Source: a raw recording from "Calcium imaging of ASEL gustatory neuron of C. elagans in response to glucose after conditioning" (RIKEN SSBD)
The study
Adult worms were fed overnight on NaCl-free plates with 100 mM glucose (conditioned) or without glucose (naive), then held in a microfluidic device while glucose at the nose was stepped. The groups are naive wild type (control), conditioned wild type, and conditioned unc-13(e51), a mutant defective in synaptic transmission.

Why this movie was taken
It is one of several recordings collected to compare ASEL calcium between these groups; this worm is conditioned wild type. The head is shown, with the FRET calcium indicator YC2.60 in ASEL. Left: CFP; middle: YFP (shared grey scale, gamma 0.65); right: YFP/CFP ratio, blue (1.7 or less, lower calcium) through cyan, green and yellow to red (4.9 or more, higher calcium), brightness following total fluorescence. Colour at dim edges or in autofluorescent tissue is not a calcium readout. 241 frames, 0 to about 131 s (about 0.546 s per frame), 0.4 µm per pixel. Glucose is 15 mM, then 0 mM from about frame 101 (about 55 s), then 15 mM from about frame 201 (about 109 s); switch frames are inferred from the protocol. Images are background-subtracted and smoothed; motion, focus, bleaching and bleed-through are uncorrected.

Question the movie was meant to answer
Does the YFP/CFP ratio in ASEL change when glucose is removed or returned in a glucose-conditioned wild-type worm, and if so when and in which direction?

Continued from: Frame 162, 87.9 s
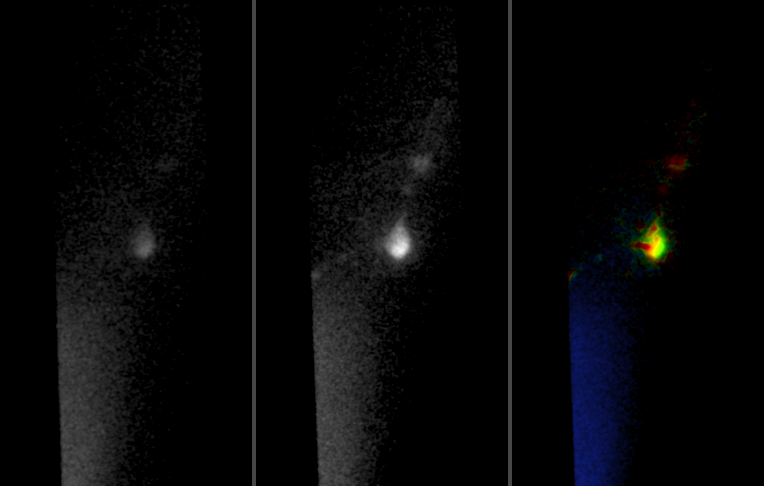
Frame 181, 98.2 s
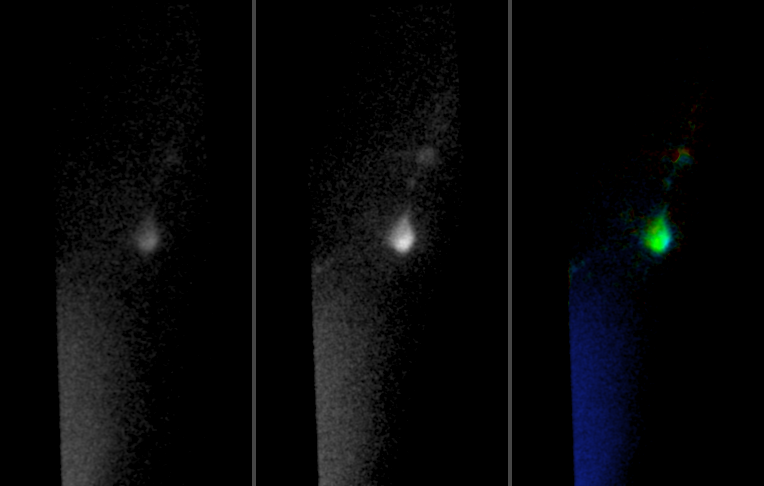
ASEL completes its rebound, holds high calcium for several seconds and then drops quickly, all in 0 mM glucose and about 11 s before its inferred return. The soma climbs from about 4.1 at 87.9 s to 4.4 at 88.4 s and stays near 4.3 to 4.5 to 95.5 s. It then falls to about 3.8 at 96.6 s and near 3.1 at 98.2 s. CFP brightens while YFP dims by more than a tenth, as expected when YC2.60 releases calcium.

Another rise and fall without a programmed step strengthens the case for repeated bouts of calcium entry, probably from intrinsic excitability or recurring synaptic input, with extrusion winning between them. The spot toward the nose, probably the axon in the nerve ring, also loses its high ratio as the soma falls, hinting that calcium drops there too. The head shift at 98.2 s may affect one flank, but not the whole-soma decline.

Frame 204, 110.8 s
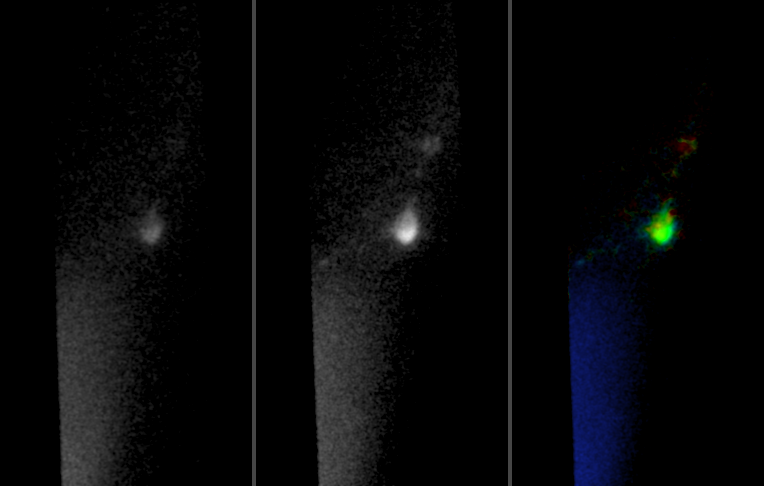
ASEL's calcium rises once more without glucose, then drops as glucose returns to 15 mM at about 109 s. The soma stays near 3.1 to 3.3 until 99.3 s, jumps to about 4.1 by 100.4 s, then stays between 3.9 and 4.4 through 109.2 s. It falls in every later frame, to 4.0 at 109.7 s, 3.8 at 110.3 s and about 3.4 at 110.8 s. YFP dims while CFP begins to brighten, so YC2.60 is probably releasing calcium as entry falls and extrusion takes over.

Returning glucose could remove the excitatory drive, opposite in direction to the removal response, and the fall starts within about a second of the inferred switch. But ASEL also dipped near 85 and 98 s with no step, and this fall comes about 12 s later, so it could be another pause between bouts. The head also slips noseward at 110.8 s, making the size uncertain. A lasting fall toward the 2.1 to 2.5 held before removal would favour a glucose effect; another rebound would weaken it.

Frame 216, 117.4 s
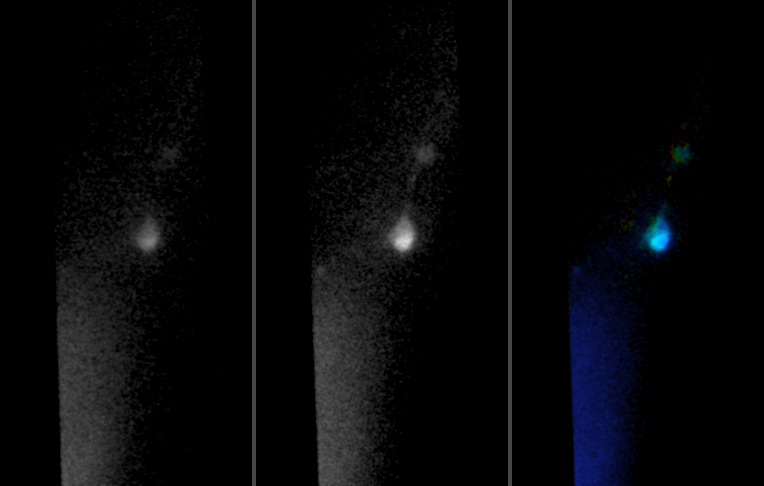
ASEL's calcium falls back to about its level before glucose removal during the first 8 s after the inferred return to 15 mM. The soma pauses near 3.3 to 3.4 until 111.9 s, then declines through about 3 at 113 s to roughly 2.3 by 117.4 s, overall like a decay with a time constant near 4.5 s. CFP brightens as YFP dims, as expected when YC2.60 releases calcium, while the gut-like tissue keeps its ratio.

This fall goes deeper than the pauses near 85 and 98 s, which bottomed out around 3 and rebounded within a few seconds. It therefore favours glucose return ending the excitatory drive over another pause, though a later rebound remains possible. Calcium entry probably shuts down, leaving pumps and buffers to clear the remainder over several seconds. The spot toward the nose, probably the axon in the nerve ring, also regains CFP and loses its high ratio, suggesting that calcium falls in the neurites too.

Opposite responses to removal and return argue against a general reaction to flow switching, but not against osmotic sensing, and cannot separate direct ciliary sensing from synaptic input.

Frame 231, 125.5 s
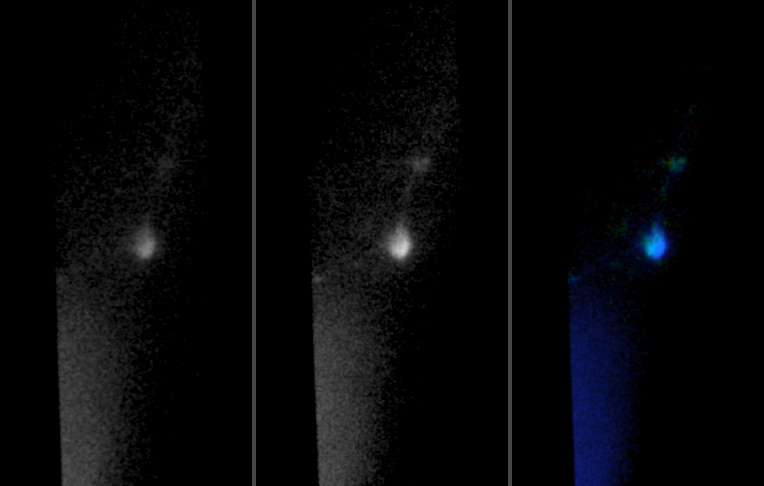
ASEL stays quiet and its calcium settles slightly lower, about 16 s after the inferred glucose return, with no rebound. The soma slips from roughly 2.3 at 117.4 s to about 2.1 by 120.1 s and then stays near 2.0 to 2.2 to 125.5 s. The fall has therefore levelled off, as expected when calcium entry is low and pumps have cleared most of the remainder. YC2.60's own slow calcium release could have stretched the last part.

The earlier pauses in 0 mM glucose turned back upward within a few seconds, so this longer quiet period strengthens the case that returning glucose removes the drive, though one return step cannot prove it. The soma now sits at or just below the lowest level before removal. That could be mild suppression below rest, but acceptor bleaching or a focus change could produce the same small difference. The higher flank is the same one as before and again fits channel offset.

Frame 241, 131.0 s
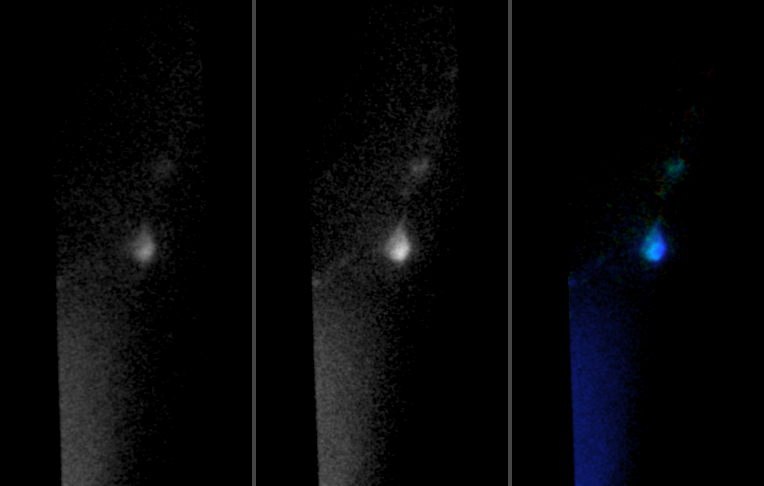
ASEL remains quiet to the end of the recording, about 22 s after the inferred glucose return. The soma stays near 2.0 to 2.1, with only flicker and the same higher flank, and neither CFP nor YFP changes lastingly. Calcium entry is probably low and balanced by extrusion. The signal is level, so progressive suppression is unlikely; the small offset below the pre-removal level could still be bleaching.

In this conditioned worm, then, ASEL calcium rises strongly at glucose removal, stays high in repeated bouts for over 50 s, and falls when glucose returns. The quiet period since about 117 s outlasts every pause seen in 0 mM glucose, which makes a chance pause less likely. Still, this is one removal and one return, with inferred switch times. ASEL also rises at removal in two naive worms of this set, so conditioning probably did not create the response, though it may change its size or duration. More unc-13 animals would test synaptic input, and an osmotic control whether glucose itself is sensed.

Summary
ASEL is a head taste neuron with a ciliated dendrite at the nose. In YC2.60, calcium-bound calmodulin increases FRET, so CFP dims, YFP brightens and the ratio rises. In constant 15 mM glucose the soma drifted: from about 2.8 up to 3.1 to 3.4 within 2 s, down to about 2.3 by 24 s, and briefly up to about 2.5 near 37 to 39 s. It held 2.1 to 2.5 until 54.6 s. At the inferred glucose removal (about 55 s) its calcium rose sharply, with the ratio at 3.5 by 55.1 s and near 4.9 by 57.3 s. During the glucose-free period it stayed mostly near 4 to 4.5, with a shallow dip to about 3.7 near 64 to 65 s and deeper ones to about 3 near 86 and 98 s, each followed by a rebound. After glucose return (about 109 s) it fell to about 2.3 by 117.4 s and stayed near 2.0 to 2.2 from 120 s to the end. Removal probably drives repeated depolarization and calcium entry; once that drive stops, extrusion restores the low level.

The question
Yes: ASEL's ratio rises when glucose is removed and falls when it returns. The movie answers timing and direction clearly for removal and fairly well for return. The rise begins between 54.6 and 55.1 s, within about a second of the inferred step, roughly doubles the ratio and far exceeds the earlier drift. The fall, from 109.2 to about 120 s with a time constant near 4.5 s, is less certain because ASEL also dipped without a step, but it went deeper and did not rebound through 131.0 s. Reciprocal CFP and YFP changes with a steady ratio in gut-like tissue support calcium. Other recordings of the set add limits. Two naive worms also rise at removal, so conditioning is probably not required. A conditioned worm (12) begins to rise about 2 s before the step and falls before return, so single-worm timing can mislead. One unc-13 worm becomes active from a few seconds after removal and quiets after return, so unc-13-dependent transmission may not be essential. One worm, one step each way and inferred switch times cannot show that glucose itself is sensed.

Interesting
1. ASEL's calcium dipped near 64, 86 and 98 s and began falling near 109.5 s, at intervals of about 21, 12 and 12 s. This could reflect intrinsic bursting, perhaps through the EGL-19 channels that give ASEL all-or-none depolarizations (PMC6401061), or recurrent synaptic input. The dips are fairly sure; a regular rhythm is a guess. Longer glucose-free recordings in wild type and unc-13 would test it, with a neuropeptide-release mutant such as unc-31 to cover input that unc-13 may leave intact.

2. ASEL drifted before any glucose step, rising at 1.6 s as the head moved and falling from about 13 to 24 s. This could be a response to loading or illumination, or spontaneous activity. I am fairly sure that the drift is real, less so of its cause. Varying the dark wait and light intensity, without glucose steps, would separate these.

3. The spot about 30 µm noseward of the soma, probably ASEL's axon in the nerve ring, and the thin process leading to it lost CFP and gained YFP in the same frame as the soma, dipped with it near 86 and 98 s, and reversed after return. Averaged over seconds, the spot's ratio goes from about 2.9 to above 5. Calcium therefore probably changes in the neurites too, though the size is uncertain because CFP is so dim, and half-second frames cannot show where it starts. Faster, brighter imaging of cilium and soma together, including in tax-4 mutants, could test whether the signal begins at the cilium.

